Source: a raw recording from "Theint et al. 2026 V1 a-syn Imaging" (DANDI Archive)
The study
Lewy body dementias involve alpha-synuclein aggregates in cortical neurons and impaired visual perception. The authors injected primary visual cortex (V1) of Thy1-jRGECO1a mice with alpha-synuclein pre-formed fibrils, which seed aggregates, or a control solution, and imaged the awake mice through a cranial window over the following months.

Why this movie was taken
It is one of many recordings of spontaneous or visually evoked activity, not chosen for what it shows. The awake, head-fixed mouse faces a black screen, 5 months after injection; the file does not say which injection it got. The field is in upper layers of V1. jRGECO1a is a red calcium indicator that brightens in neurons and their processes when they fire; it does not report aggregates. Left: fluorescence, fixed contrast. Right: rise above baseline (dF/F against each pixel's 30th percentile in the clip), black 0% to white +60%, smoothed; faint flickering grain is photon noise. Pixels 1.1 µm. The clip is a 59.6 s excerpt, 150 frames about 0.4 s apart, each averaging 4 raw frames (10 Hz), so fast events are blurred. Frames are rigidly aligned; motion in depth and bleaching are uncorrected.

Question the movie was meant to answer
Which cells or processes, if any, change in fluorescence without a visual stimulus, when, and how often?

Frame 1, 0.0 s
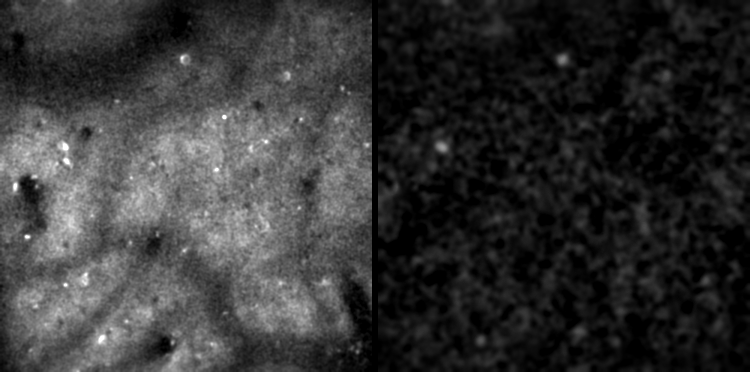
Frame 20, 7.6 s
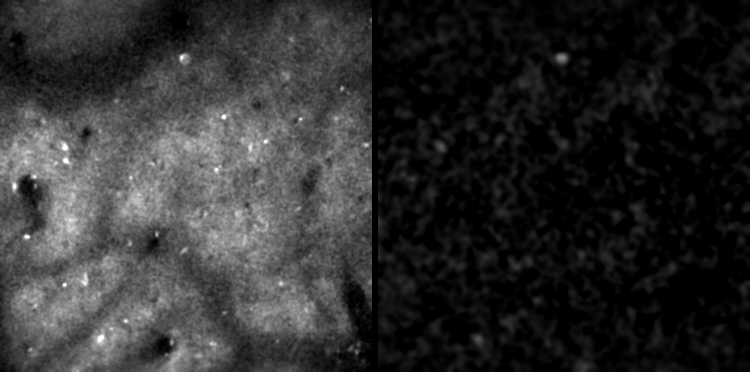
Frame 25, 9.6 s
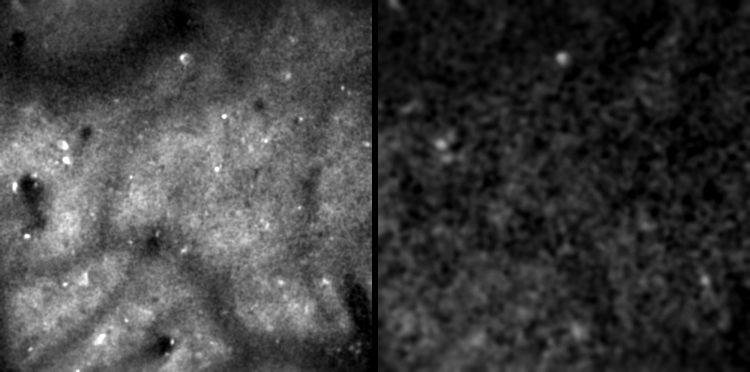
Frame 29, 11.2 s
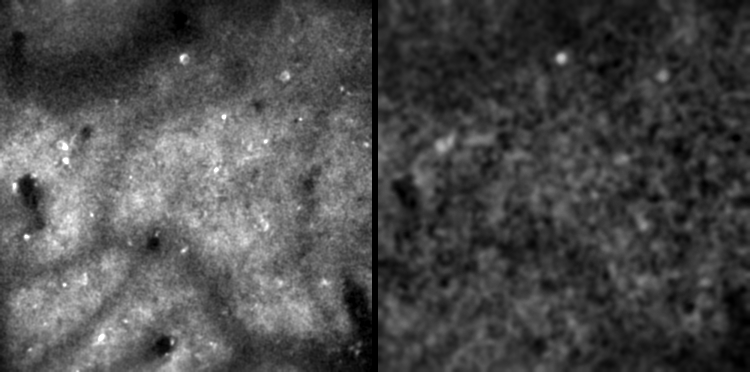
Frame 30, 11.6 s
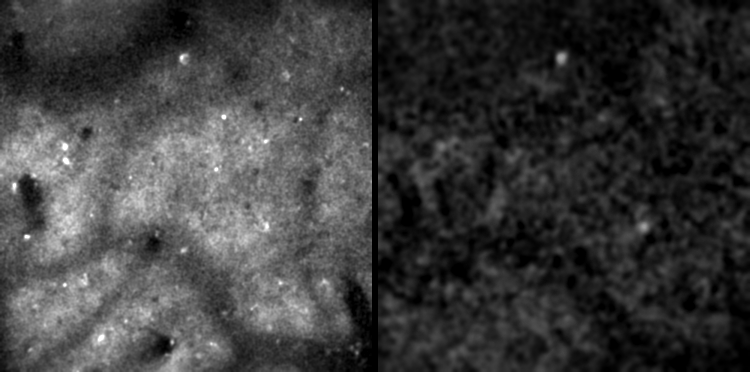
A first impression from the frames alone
A small, distant group of bodies fires together repeatedly, mostly without a neuropil event. Frames: the upper ring and the cluster's upper body rise in the same samples throughout (0.4, 4.4, 25.2, 50.0, 55.2, 58.0-58.4 s). The notes give a correlation of 0.82, falling to about 0.25 or less when one trace is shifted. The wedge-shaped body joins less tightly. Several joint bouts (50.0, 55.2, 58.0 s) occur with neuropil low, and bodies between them stay dark, so a field-wide signal is not enough to explain it. Established: pairwise correlations in awake V1 are usually low, but spontaneous ensembles are known. Inference: strong shared input, direct coupling, or two compartments of one neuron (for example a soma and a swollen process). The last would be the most surprising.

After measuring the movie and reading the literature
Two distant brain cells often brighten together
In one minute from an awake mouse's visual cortex, a cell body brightened together with another cell body about 165 µm away in 11 of its 13 clear events, more than chance gives, although the other cell also had 8 of 19 events without it; why they are linked is untested.

What could not be settled comes first. The clip has no behaviour record, reference channel or z-stack, and 0.4 s samples hide the order of firing. The decisive control, removing depth motion, is only partly available and came out mixed: background components far from the cells predict the ring-shaped cell (out-of-sample R² 0.53; 0.25 at the field centre), and removing them lowers the pair's correlation from 0.85 to 0.56 or 0.73. An injected artificial cell shows that this is not filter leakage. It may be neuropil of the same network or a focus change; fixed spots favour the former, since they explain almost none of the ring (R² 0.04).

Within those limits the observation holds. The ring and the cluster's upper body, about 165 µm apart, correlate at 0.84–0.85; shifting one trace never gives more than 0.22. The correlation is 0.71–0.91 in 6 of 6 ten-second windows. The upper body has a ring event beside it in 11 of its 13 events, but the ring fires in 8 of 19 events without it. So they do not fire together every time.

The wedge joins less tightly (r 0.63; 6 of its 7 events, 6 of the ring's 19), and a body near the bottom left, unlisted by the first reader, has r 0.64 but weaker event support. Four other active bodies do not join. Some listed bouts were field-wide (25.2, 58.4 s), others not (55.2, 58.0 s).

At 0.4 s no other distant pair exceeds 0.8 in five other movies (0 of 3,919), but with 1.2 s bins 8 pairs in 2 of 5 do. Tightness is therefore unusual here, not unique.

Processing: 1 px smoothing and rigid alignment cannot link places 165 µm apart. Averaging four raw frames can raise a correlation by blurring onsets; coarser bins raise it only from 0.85 to 0.87, but finer ones cannot be tried. The excerpt is 60 of 300 s, so persistence is unknown.

Both active areas look like cell bodies, and their amplitudes do not scale together. Two neurons sharing input fits better than two parts of one neuron; that input is inferred. Spontaneous ensembles in awake mouse V1 are already known (PMC8376248), and average awake correlations are near 0.02. The injection is unknown, so nothing here bears on alpha-synuclein, and the source paper could not be opened. I rate this a clear, real example of a known phenomenon.

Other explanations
1. Depth motion, wholly or in large part (about 12%, raised). For: 10 background components predict the ring out of sample, R² 0.53 with a 40 px mask (shift-null max 0.14) and 0.25 at the field centre (null max 0.18). An artificial cell injected with the ring's reversed trace was not picked up (R² −0.06 and 0.01), so filter leakage does not explain this. Fixed spots predict the ring slightly, R² 0.04 against null 95th percentile −0.01. Against: that is tiny; spots vary 3–6.5%, partial r 0.81; the ring rises up to 60% while its surround changes little; background components may equally be neuropil of the same network.
2. Field-wide neuropil (<3%): partial r 0.84 after whole-field or local neuropil; four active bodies do not join.
3. In-plane motion (<3%): shifts at most 0.25 px, partial r 0.80.
4. Two compartments of one neuron (about 4%): soma-like shapes, 8 of 19 unmatched ring events; no joining path in the seed map. A process near the upper body co-varies weakly (r 0.24). No z-stack, so not excluded.
5. Direct or electrical coupling (about 5%): cannot be tested; lag −0.02 to 0.08 s comes from 0.4 s samples.
6. Chance (<1% for the pair): automatic-ROI shift null over all distant pairs, 99th percentile 0.62, against 0.82.

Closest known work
Nearest: PMC8376248 (opened, passages): spontaneous co-active ensembles in layer 2/3 V1 of awake mice, over 50% stable across sessions. Same: small spontaneous groups in awake V1. Differs: GCaMP6, tracked over weeks. Left as new: only this pair's tightness at 0.4 s, in one mouse.
PMC4338011 (opened, passages): awake spontaneous pairwise r averages 0.023 over 26,350 pairs, and falls weakly with distance; OGB dye, different analysis.
PMC8643497 (opened, passages): fibril-seeded somatosensory cortex; correlations raised during whisking, not stationary epochs. Injection here unknown.
PMC6181368 (opened, passages): indicator accumulates in lysosomes in Thy1-jRGECO1a mice; a likely but untested identity for the bright blob.
PMC5030095 (opened, passages): in darkness most VIP and PV cells stay locomotion-responsive, excitatory cells largely not; this weakens a simple locomotion account if these are excitatory cells.
PMC6974354 (abstract only, not opened): correlated transients across a layer 5 tuft; precedent for the one-neuron reading, but in dendrites.

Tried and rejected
- Single bout or slow trend: rejected.
- Display clipping: rejected with unclipped pixels.
- First background-component regression (r 0.39–0.41) used filtering that let cell signal cross the mask. Masked versions gave 0.44 (16 px), 0.48 (16 px), 0.56 (40 px) and 0.72–0.73 (centre). I first blamed residual leakage; the injected-cell control does not support that, so I withdraw it.
- Matching this field to other sessions of mouse 627: failed.
- Automatic detection also picked vessel-edge sites (31,184) and (33,201) in the main movie, so its pair counts are not all cells.
- A swollen process as the cluster body: not supported.
- Tests that cannot be run: 10 Hz onsets, the other 240 s, behaviour, z-stack, months, visual stimulation of the same cells.
- A check failed (module); one search refused.

